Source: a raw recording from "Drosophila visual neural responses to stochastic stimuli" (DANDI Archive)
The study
The authors alter ion channel expression in single cell types of the Drosophila motion-detection circuit and ask how the timing of excitatory and inhibitory inputs relates to the speed tuning of the direction-selective T4 (light edges) and T5 (dark edges) cells. T4 receives excitation from Mi1 and Tm3 and inhibition from Mi4 and CT1.

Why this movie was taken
It is one of many recordings made to compare manipulated flies with genetic controls. This living female fly overexpresses the potassium channel slowpoke in Mi1. T4 and T5 in the optic lobe express GCaMP6f (brighter when calcium rises), imaged by two-photon at 930 nm. Left: fluorescence, fixed contrast. Right: dF/F against each pixel's 25th percentile in the clip, black -100%, white +670.8%. The session included sine-wave gratings; what was shown during this clip is not stored. It covers 0 to 59.69 s, the start of a longer recording: 195 frames, each averaging 4 raw frames (about 0.31 s), assuming 13 Hz. Scale not recorded. Frames appear already motion-corrected; 378 of 780 raw frames were moved back, leaving black margins and possible jumps, so changes near the edges are unreliable. Horizontal stripes or uniform flicker are probably stray stimulus light. The clip was not chosen for its content.

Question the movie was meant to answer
Does T4/T5 calcium fluorescence change during the visual session in this fly and, if so, where and when?

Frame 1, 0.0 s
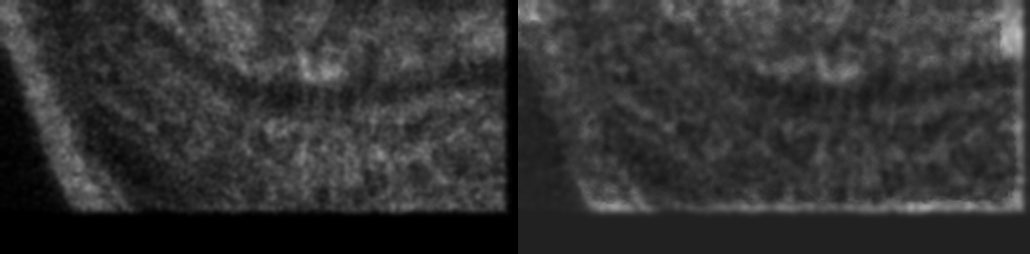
T4 and T5 are the fly's first direction-selective neurons: T4 compares light-edge signals in medulla layer M10, T5 dark-edge signals in the first layer of the lobula. From other work, both send axons to the lobula plate, where four layers each carry one preferred direction [PMC6338461]. T4 raises its calcium when excitation from Mi1 and Tm3 and inhibition from Mi4 and CT1 arrive with the right offset, so input timing should shape which speeds it prefers. Here Mi1 carries extra slowpoke, a calcium-activated potassium channel that probably curtails its depolarization and so alters the excitation reaching T4. T5 lacks Mi1 as a major input and should be less directly affected.

GCaMP6f outlines layered neuropil: a slanted band at the tissue margin, then two broad grainy territories separated by a darker curved gap crossed by faint striations, perhaps neurites. This layout would suit T4 dendrites in M10 beside the layered T4/T5 terminals of the lobula plate, but one frame cannot prove it.

Most of the arbor looks near its low-calcium level, with weak, mottled dF/F. One small patch bordering the gap is brighter in both fluorescence and dF/F, suggesting modest local calcium elevation, though one frame cannot establish a response. The bright rim follows the motion-correction border, so I don't read it as activity.

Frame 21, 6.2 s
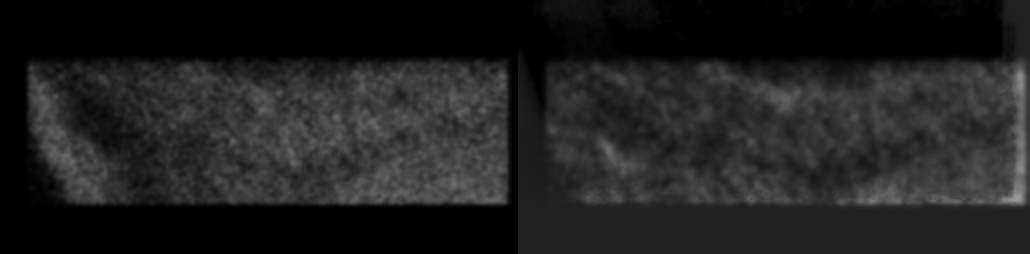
The T4/T5 arbor shows no sustained calcium response over these six seconds; instead, the brain itself seems to move at the end. The bright patch bordering the gap has faded by 0.9 s. GCaMP6f decays over a few hundred milliseconds, so this could be the tail of a brief local calcium transient in a few terminals, but a small tissue shift or photon noise could also explain it. Both territories then dim slightly and their grain softens through 5.2 s, more like slow focal drift or bleaching than inhibition of T4 or T5.

By 6.2 s the layered neuropil has lost its dark gap, and the marginal band is displaced and curved while a large strip of tissue is missing. The fly probably moved its head or proboscis, shifting the brain sideways and perhaps in depth. The new dF/F streaks near the band and above mid-arbor therefore probably reflect displaced tissue measured against the wrong baseline, and say nothing reliable about slowpoke's effect on Mi1 input.

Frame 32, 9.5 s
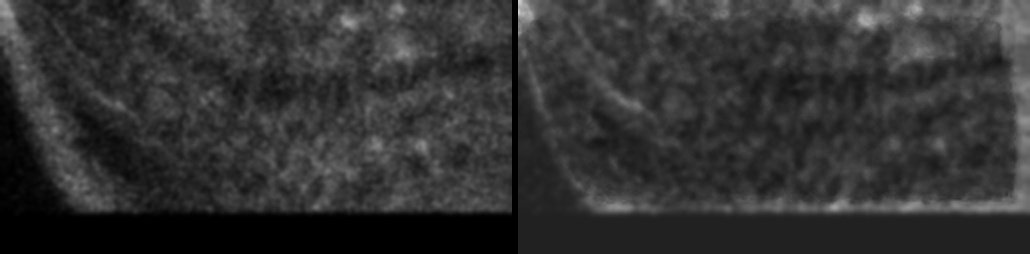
The brain is settling back after the movement, and the T4/T5 arbor shows no calcium rise filling either territory. The displacement lasts through 6.8 s, and the dark gap between the two territories is back by 7.4 s after a partial frame at 7.1 s, so the gap had only moved out of view. The return is not exact: from 8.3 s thin curved processes appear beside the marginal band, and by 9.5 s fine striations cross the gap. These are probably neurites coming into the focal plane, which implies a shift in depth as well as sideways.

Several small spots are brighter at 9.5 s, mostly beyond the gap on the side away from the main arbor, with fainter ones within it. They appear along with the new fine structure, so strongly labelled neurites in a new plane could explain them. Two control flies of the dataset also light up separate clusters within about half a second of this time, however, so a local calcium rise in T4/T5 terminals, triggered by something shown to every fly, is at least as likely. Spots that fade while the neurites stay sharp would favour calcium. The effect of slowpoke in Mi1 can't be judged here.

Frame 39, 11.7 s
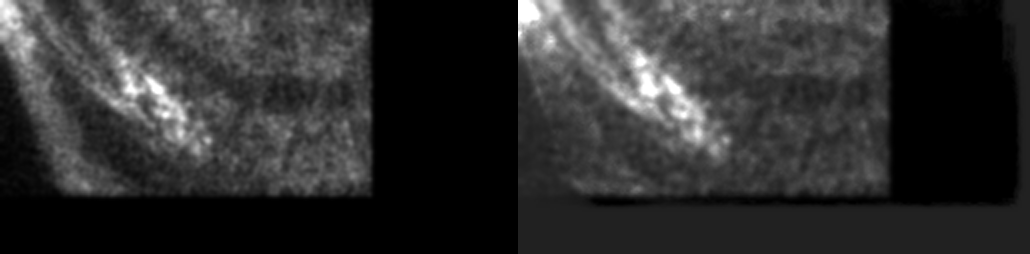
A group of T4/T5 processes between the marginal band and the main arbor now carries a strong calcium rise, most likely driven by the visual stimulus. The thin process there fades until it is barely visible by 10.5-11.1 s. Two parallel strands then brighten at 11.4 s, and by 11.7 s they form a longer, beaded bundle with several-fold higher dF/F, reaching farther toward the arbor. One end of the marginal band brightens with them while its lower part stays dim, as if activity were entering the field from one side. The beads are probably varicosities or terminals.

The gap and the band keep their places, so a tilt in depth is an unlikely cause. The wide strip of lost tissue may mean that the brain jerked, or that the motion correction was pulled by the bright bundle. Four other flies of the dataset, two of them controls, start a similar travelling response between about 11 and 12 s, which a shared stimulus explains and chance movement does not. T4 and T5 are retinotopic, so an edge would activate only the columns looking at it, and neither broad territory needs to rise with the bundle.

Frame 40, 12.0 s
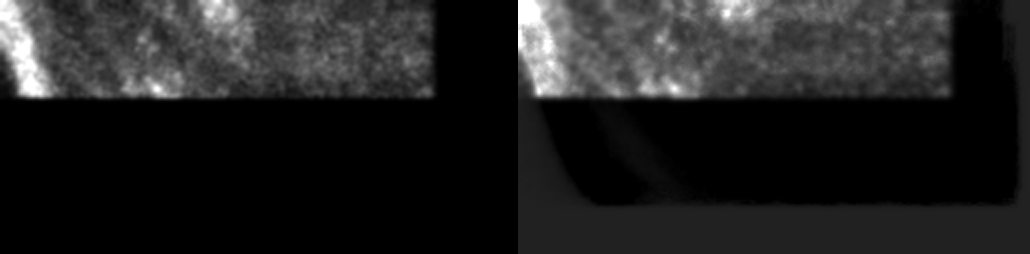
T4 calcium probably peaks in the marginal band here, although half of the neuropil is out of view. The part of the band still visible reaches about three and a half times the arbor's typical fluorescence, up from 1.3 times at 11.1 s. If this band is M10, where T4 dendrites meet Mi1 and Tm3, a light edge is now exciting T4 despite the extra slowpoke in Mi1. T5 has no dendrites there.

Within one 0.3 s step, motion correction discards about half of the tissue that was still visible, including the gap's lower territory. What remains still lies in its usual place, so the loss says more about the correction than about a new view of the brain. The beaded bundle is reduced to dimmer spots at the cut edge, and its true brightness cannot be judged because much of its site is missing. A separate patch brightens beyond the gap's position, perhaps terminals of other T4 or T5 cells looking at the same part of the scene.

Band and patches brighten together within half a second, which suits a shared visual input better than a refocus. The black dF/F area is absent tissue, not T4/T5 inhibition.

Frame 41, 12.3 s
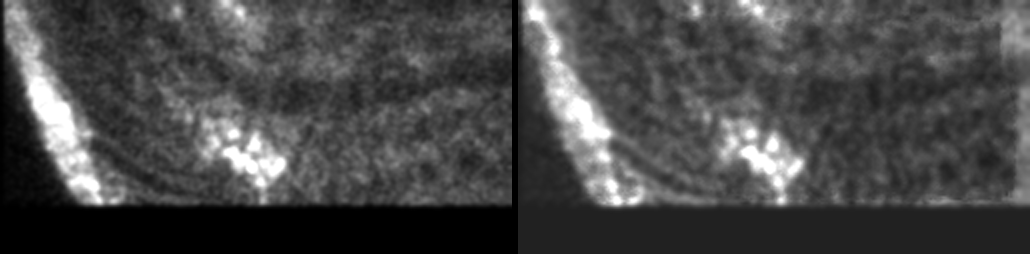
The calcium response is moving through the T4/T5 arbor, away from the marginal band. The bundle of 11.7 s is replaced by a compact cluster of rounded, strongly fluorescent spots deeper in the lower territory and farther from the band, with dF/F still several-fold. The spots look like clustered terminals or varicosities. Two flies with unmanipulated Mi1 show matching clusters at this moment, so this is probably the next set of retinotopic columns answering the same stimulus.

The band has brightened along its length: at 11.7 s only its upper end was bright, and now its lower half is too, resolving into rounded clumps. A wave along a row of T4 dendrites would look like this, and the clumps may be single columns or bundled dendrites. Its light in step with the arbor suggests that the stimulus is a moving light edge, which would drive T4, but the stimulus is not recorded.

Most of the broad neuropil stays low, as expected if few columns see the edge at once. The gap is faint and fine curved striations run inward from the band, so a small change of plane is possible but cannot explain so ordered a response. Slowpoke's effect on timing remains untestable here.

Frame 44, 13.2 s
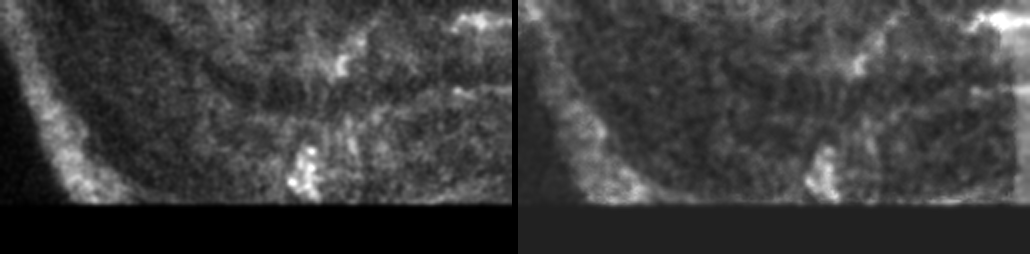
The T4/T5 calcium response keeps travelling, lighting successive groups of processes away from the marginal band rather than the whole arbor. The compact cluster gives way at 12.6 s to two groups. The one nearer the band fades by 12.9 s while its neighbour peaks, then dims by 13.2 s while keeping its outline and position, fast enough for GCaMP6f decay. Brightening meanwhile appears along both borders of the gap, farther from the band, and by 13.2 s reaches the far edge of the view, where dF/F is less trustworthy.

T4 and T5 are known to be retinotopic, so a moving edge would recruit neighbouring columns in this order. Four other flies, two of them controls, show a sweep in the same order at nearly the same time, so a shared visual stimulus is the likely cause, although what was shown is not stored. The band falls from about 2.8 to 1.6 times the arbor level over this second, as T4 dendrites should once a light edge has passed.

The gap and its striations sharpen slightly, so some refocusing contributes to texture. Comparing this sweep's timing with controls would need matched viewing positions, so slowpoke's effect remains unresolved.

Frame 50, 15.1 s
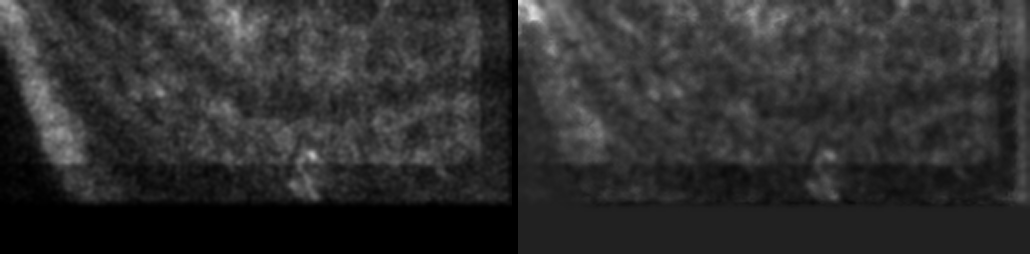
The local T4/T5 calcium rise probably subsides here, then a weaker set of processes may become active before movement intervenes. The patch on the gap's upper border is largely gone by 13.5 s, and those at the far edge by 13.8 s. The gap and its striations stay in place, so the losses fit GCaMP6f decay better than a large refocus. The cluster near the lower margin dims only slowly and keeps its outline through 14.8 s, so much of its signal is probably strongly labelled neurite, with any calcium transient on top.

At 14.5 s a short process brightens on the gap's lower border, nearer the marginal band, while a patch strengthens in the territory across the gap. By 14.8 s the process is dimmer and more spots lie beyond it. A second passage of stimulus-driven input is possible, but not established. At 15.1 s the brain shifts again: spots and curved striations near the band could be refocused neurites, and the darkened borders reflect partly missing raw frames, not inhibition.

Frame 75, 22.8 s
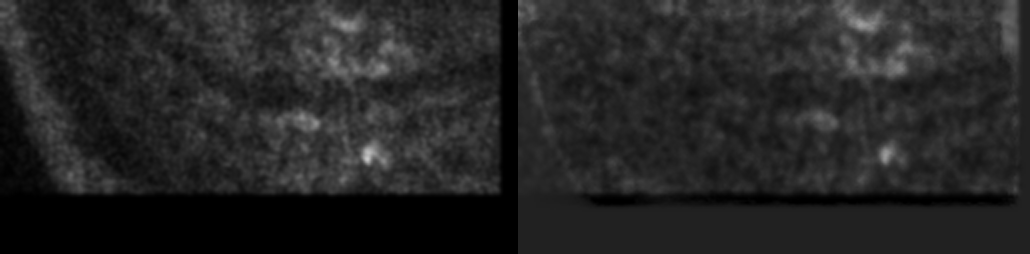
Local T4/T5 calcium activity is now probably appearing in new places, with no rise across the whole arbor. The cluster near the lower margin is compact and bright at 17.5 s, faint and blurred at 19.1 s, partly back with a similar outline at 20.3 s, and gone by 21.5 s although most of its site is still in view. This weakens my view that most of its signal was constant labelled neurite: repeated activation of the same processes fits, as does drifting in and out of focus.

Both territories are quiet at 21.5 s. By 22.8 s separate groups are bright on both sides of the gap and deeper in the lower territory, while the gap and marginal band stay nearly in place, so a sideways shift cannot explain them. Input to one retinotopic region could reach several T4/T5 compartments together, but a faint striation across the gap leaves some refocusing possible. The dimmer band and background suggest slow focal drift or bleaching. Neither a stimulus link nor slowpoke's effect can be inferred.

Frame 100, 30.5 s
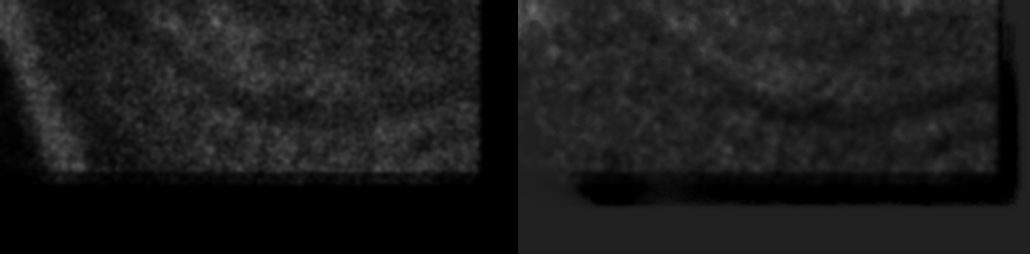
A second calcium response travels through the T4/T5 arbor away from the marginal band, and both territories then fall quiet. The groups seen at 22.8 s are gone by 23.7-24.0 s. A strand beside the band lights at 23.7 s, parallel strands ending in a bright clump follow at 24.0 s, and the bright group then moves deeper into the lower territory, reaching a compact cluster near the lower margin at 24.9-25.2 s. Four other flies, two of them controls, show the same sweep within about half a second, so a shared stimulus is again likely and displacement is not the main cause.

The route repeats that of 11.7-12.9 s, but this time the band shows no comparable rise. If the band is M10, T4 dendrites are silent and T5 carries the response, as a dark edge moving the same way would produce. The strip lost at 24.0-24.3 s falls on the brightest moment, so motion correction may have followed the bright patch.

By 25.5 s the cluster is already much dimmer, and at 26.5 s it keeps only a faint forked outline, as expected when GCaMP6f decays. The gap blurs at 28.0 s and sharpens at 29.2 s without the cluster returning. Slowpoke's effect remains unresolved.

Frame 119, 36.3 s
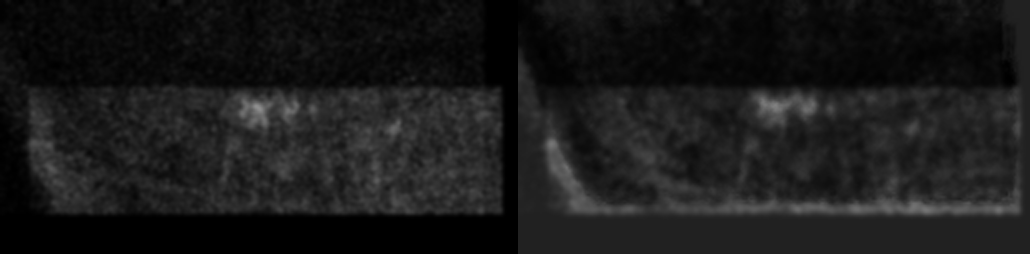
A third calcium response sweeps through T4/T5, this time toward the marginal band, opposite to the two before. After about three quiet seconds, a clump on the gap's lower border brightens several-fold at 34.2 s, with smaller groups beyond the gap and deeper in the lower territory. The bright row then slides along the border to the band by 35.1 s. The gap and band stay nearly in place, and four other flies, two of them controls, show the same reversed order at about this time, so a stimulus moving the other way is the likely cause.

The band doubles in brightness relative to the arbor between 34.2 and 35.1 s, then fades. If it is M10, T4 dendrites are responding to a light edge. The active row hugs the gap, whereas the earlier sweeps ran deeper in the same territory. Opposite directions in neighbouring strata are what lobula plate layers should show [PMC6338461].

By 35.4 s the row has faded, but at 35.7-36.0 s a clumped group is bright on the gap's lower border. It keeps its place when part of the view is lost at 36.3 s, so that loss did not bring it into focus. It outlasts the sweep, so it may be a strongly labelled terminal or separate activity.

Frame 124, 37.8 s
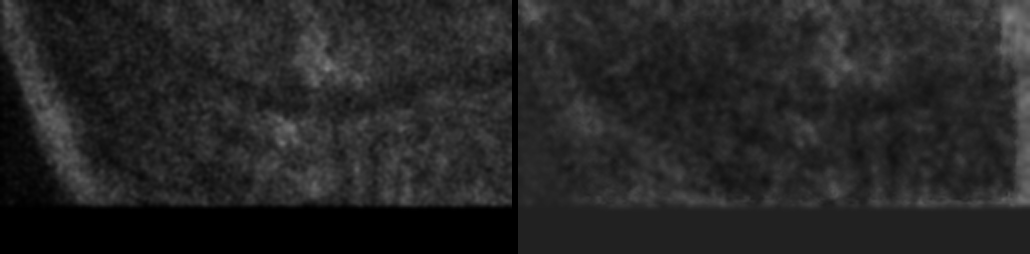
T4/T5 may carry some local calcium activity through this movement, although most of what changes is brain position. The brain stays displaced until about 37.2 s, and the main clump on the gap's lower border, already bright at 35.7 s, stays bright at the same place in the tissue. Its smaller neighbours fade by 36.9 s, as does the thin process. At 37.2 s the process and a curved striation return, suggesting a plane close to that at 36.3 s, yet the neighbours do not. That makes GCaMP6f decay in them plausible, while the lasting main clump is probably a strongly labelled terminal or neurite, or a site with sustained calcium.

By 37.8 s the gap and its striations are back, with modestly bright groups on both sides and a smaller one deeper in the lower territory. The group on the lower border occupies nearly the same place in the tissue as the main clump, once the shift is allowed for. The arrangement recalls 22.8 s, so repeated input to one retinotopic region is possible. No travelling response appears here in any of the other flies, so spontaneous activity or labelling is as likely as vision. Slowpoke's effect remains unresolved.

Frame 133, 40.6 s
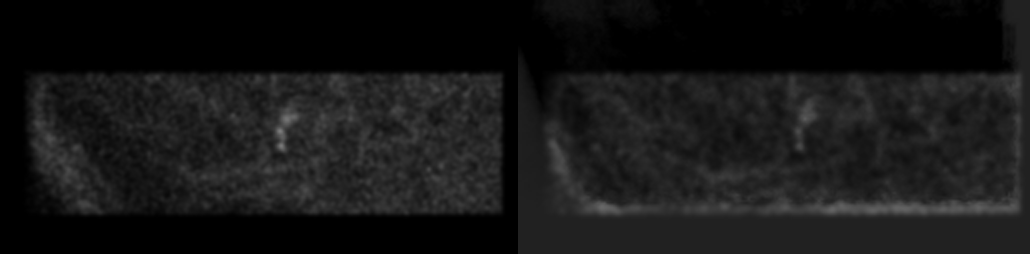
Local T4/T5 calcium activity probably continues on both sides of the gap until the brain moves again. The group across the gap stays bright through 38.8 s, while the one on its lower border dims and a deeper cluster in that territory brightens strongly. By 39.4 s both bright groups have faded, a loss GCaMP6f decay allows. Because these sites change separately while the gap and marginal band stay nearly in place, this strengthens the calcium reading at 37.8 s.

A faint branching process then appears below the gap. By 39.7 s a beaded cluster lies near the lower margin, and at 40.0 s a broader one sits closer to the gap. Successive inputs to neighbouring terminals or dendrites could do this, but the changing outlines and lost striations also suggest refocusing.

At 40.6 s a wide strip of tissue is lost and the gap is unrecognisable, so the remaining beaded process may be a displaced neurite rather than new activity. Slowpoke's effect remains unresolved.

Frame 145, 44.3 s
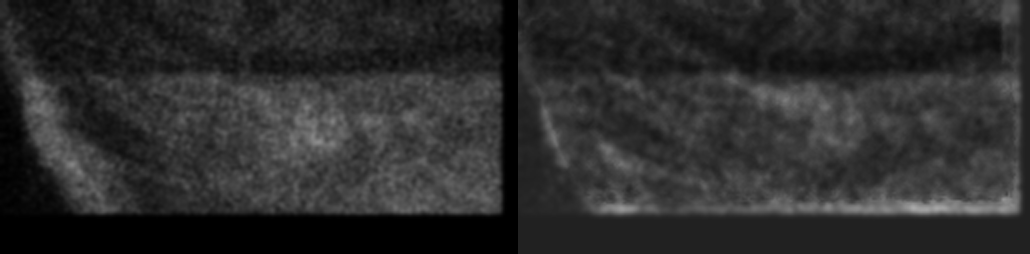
The T4/T5 arbor shows no clear travelling response here, because the brain stays mostly displaced until about 43.4 s and then swings back and forth. The beaded process near the middle of the remaining neuropil is almost gone by 41.2 s, partly returns at the same site at 41.8 s, gives way to faint scattered spots by 42.5 s, and is bright again at 42.8 s. GCaMP6f could decay and rise this fast, so my displaced-neurite reading at 40.6 s is less secure, but small depth shifts during sustained displacement could make one labelled process flicker in the same way.

At 43.7 s the gap is back, with only weak spots in the territory below it. At 44.0 s it is lost again, and by 44.3 s the lower territory carries a broad, diffuse brightening of modest dF/F. The marginal band brightens by about the same half over these three seconds. A rise shared so evenly by both is better explained by a change of plane than by T4/T5 calcium, and raw frames from different brain positions are probably averaged. The darker tissue above the straight boundary reflects partly missing frames, not inhibition.

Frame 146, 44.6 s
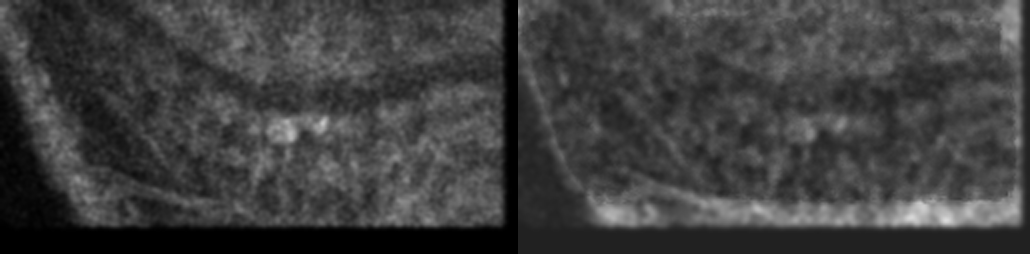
The brain is back near its usual place, and a small pair of T4/T5 processes on the gap's lower border now stands out, possibly with modestly raised calcium. The gap is sharp again and the territory across it has regained its brightness, confirming that the darkness there at 44.3 s was missing data. The diffuse brightening has resolved into grain around two compact clumps, so its smooth look was probably blur from averaging different brain positions. Both territories and the marginal band nevertheless remain well above their level at 41.5 s. Because they rise together, a shift to a more strongly labelled plane is likelier than a calcium rise in every cell.

The clumps are clear in fluorescence, but their dF/F is only modest, far below the several-fold rises seen earlier. They sit close to where a clump persisted through the movement at 36-37 s, so they could be a strongly labelled neurite or terminal, or a weak local response. The thin curved processes beside the marginal band sharpen in the same 0.3 s step, which favours refocusing. If the clumps fade while those processes stay sharp, calcium would become likelier. The bright dF/F strip along the lower edge follows the correction border and is not activity.

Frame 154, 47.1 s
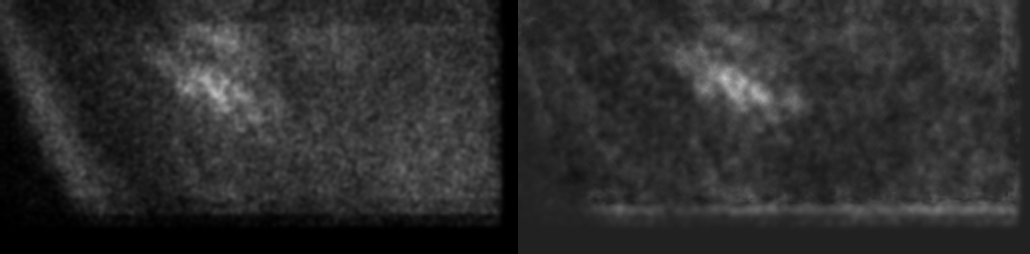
A fourth calcium response sweeps through T4/T5 toward the marginal band, after about two seconds with only weak activity. At 46.5 s a compact cluster on the gap's lower border brightens several-fold, with a smaller patch across the gap. By 46.8 s the bright group is an elongated row nearer the band, and at 47.1 s it is nearer still, with a second patch beyond the gap keeping pace. Four other flies, two of them controls, show the same order within about a second, so a shared moving stimulus is the likely cause. The gap is not recognisable at 47.1 s, so blur softens the group's outline.

The path runs close to the gap, as in the sweep at 34.2-35.1 s, but the band does not brighten relative to the arbor this time. If the band is M10, T4 dendrites are silent and T5 carries the response, as a dark edge moving in that direction would produce.

The pair noted at 44.6 s blurs, sharpens with the gap at 45.5 s and remains at 46.2 s, so its steady signal is probably labelling. At 46.5 s the same site brightens well above that, so calcium adds to it when the sweep arrives. Slowpoke's effect remains unresolved.

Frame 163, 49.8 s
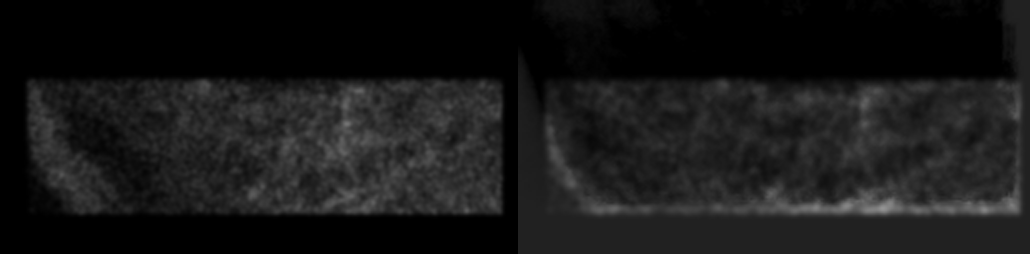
The T4/T5 response finishes its run toward the marginal band at 47.4 s and then fades within about a second. The gap is sharp again at 47.4 s, and two beaded rows lie along its borders, both nearer the band than the groups at 47.1 s, so the two sides of the gap follow the stimulus together. The band itself stays at its usual level relative to the arbor, as T4 dendrites would if the response belonged to T5. By 48.0 s the rows are much dimmer, with small remnants along the gap, and by 48.6 s these are nearly gone, a loss GCaMP6f decay allows.

A short process deeper in the lower territory stays visible through 49.2 s, as does the gap. This makes decay more likely than a large refocus, although the fine striations change and some depth drift remains. Matching retinotopic positions in different layers could activate both borders at once.

Both territories are then mostly quiet until the brain shifts at 49.5-49.8 s. The gap and active sites leave view, so their later state, and slowpoke's effect, are unknown.

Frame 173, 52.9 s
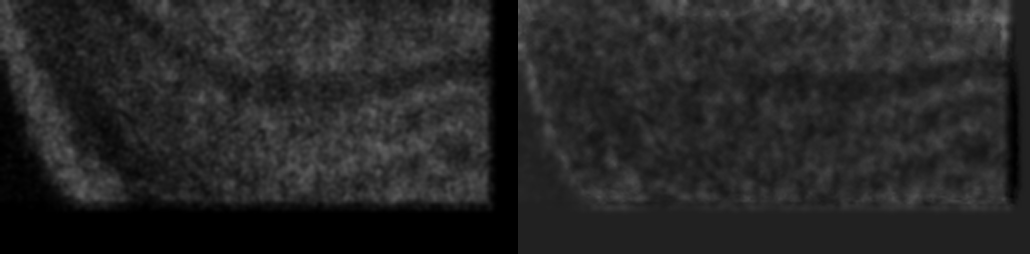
T4/T5 show no convincing calcium response here; the brain swings out of its usual position twice, then settles with both territories quiet. While it is displaced at 50.5 s, parallel striations sharpen within the remaining neuropil, probably neurites running through a different plane. It returns at 50.8 s with only weak spots, and by 51.4 s is displaced again, this time with the striations faint, so similar sideways shifts do not bring back exactly the same depth.

At 52.0 s thin curved processes appear in the lower territory, and dF/F rises along the gap's lower border. The gap lies slightly off its later position, so labelled neuropil probably sits where the baseline was dark, which would raise dF/F without calcium. Both features are largely lost as the gap blurs at 52.3 s. By 52.9 s the gap is sharp, and the rows bright at 47.4 s remain quiet, consistent with that response having ended, although activity during the displacements could have been missed. Slowpoke's effect remains unresolved.

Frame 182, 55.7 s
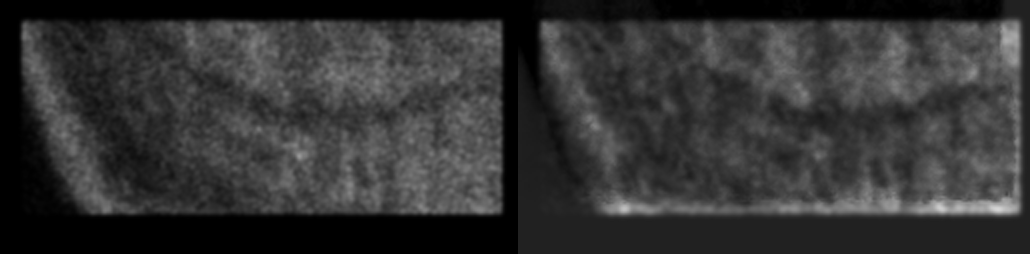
T4/T5 show at most a weak local calcium rise here, as the brain keeps shifting in position and depth. One small clump just below the gap stays visible from 53.5 to 55.4 s, through repeated blurring and sharpening. At 55.7 s a clump at a similar place relative to the gap has moved with the displaced neuropil. That persistence suggests a strongly labelled terminal or neurite more than a brief response, though sustained calcium could contribute.

A short row along the gap's lower border, farther from the marginal band, brightens at 54.8 s and is mostly lost by 55.4 s. GCaMP6f could follow such a transient, but the gap and the striations near the band sharpen and blur with it, so refocusing is at least as likely.

At 55.7 s broad patches brighten across the gap within 0.3 s of the shift. Labelled tissue now covers the gap's former site, where the baseline was darker, so displacement probably explains much of this dF/F. Slowpoke's effect remains unresolved.

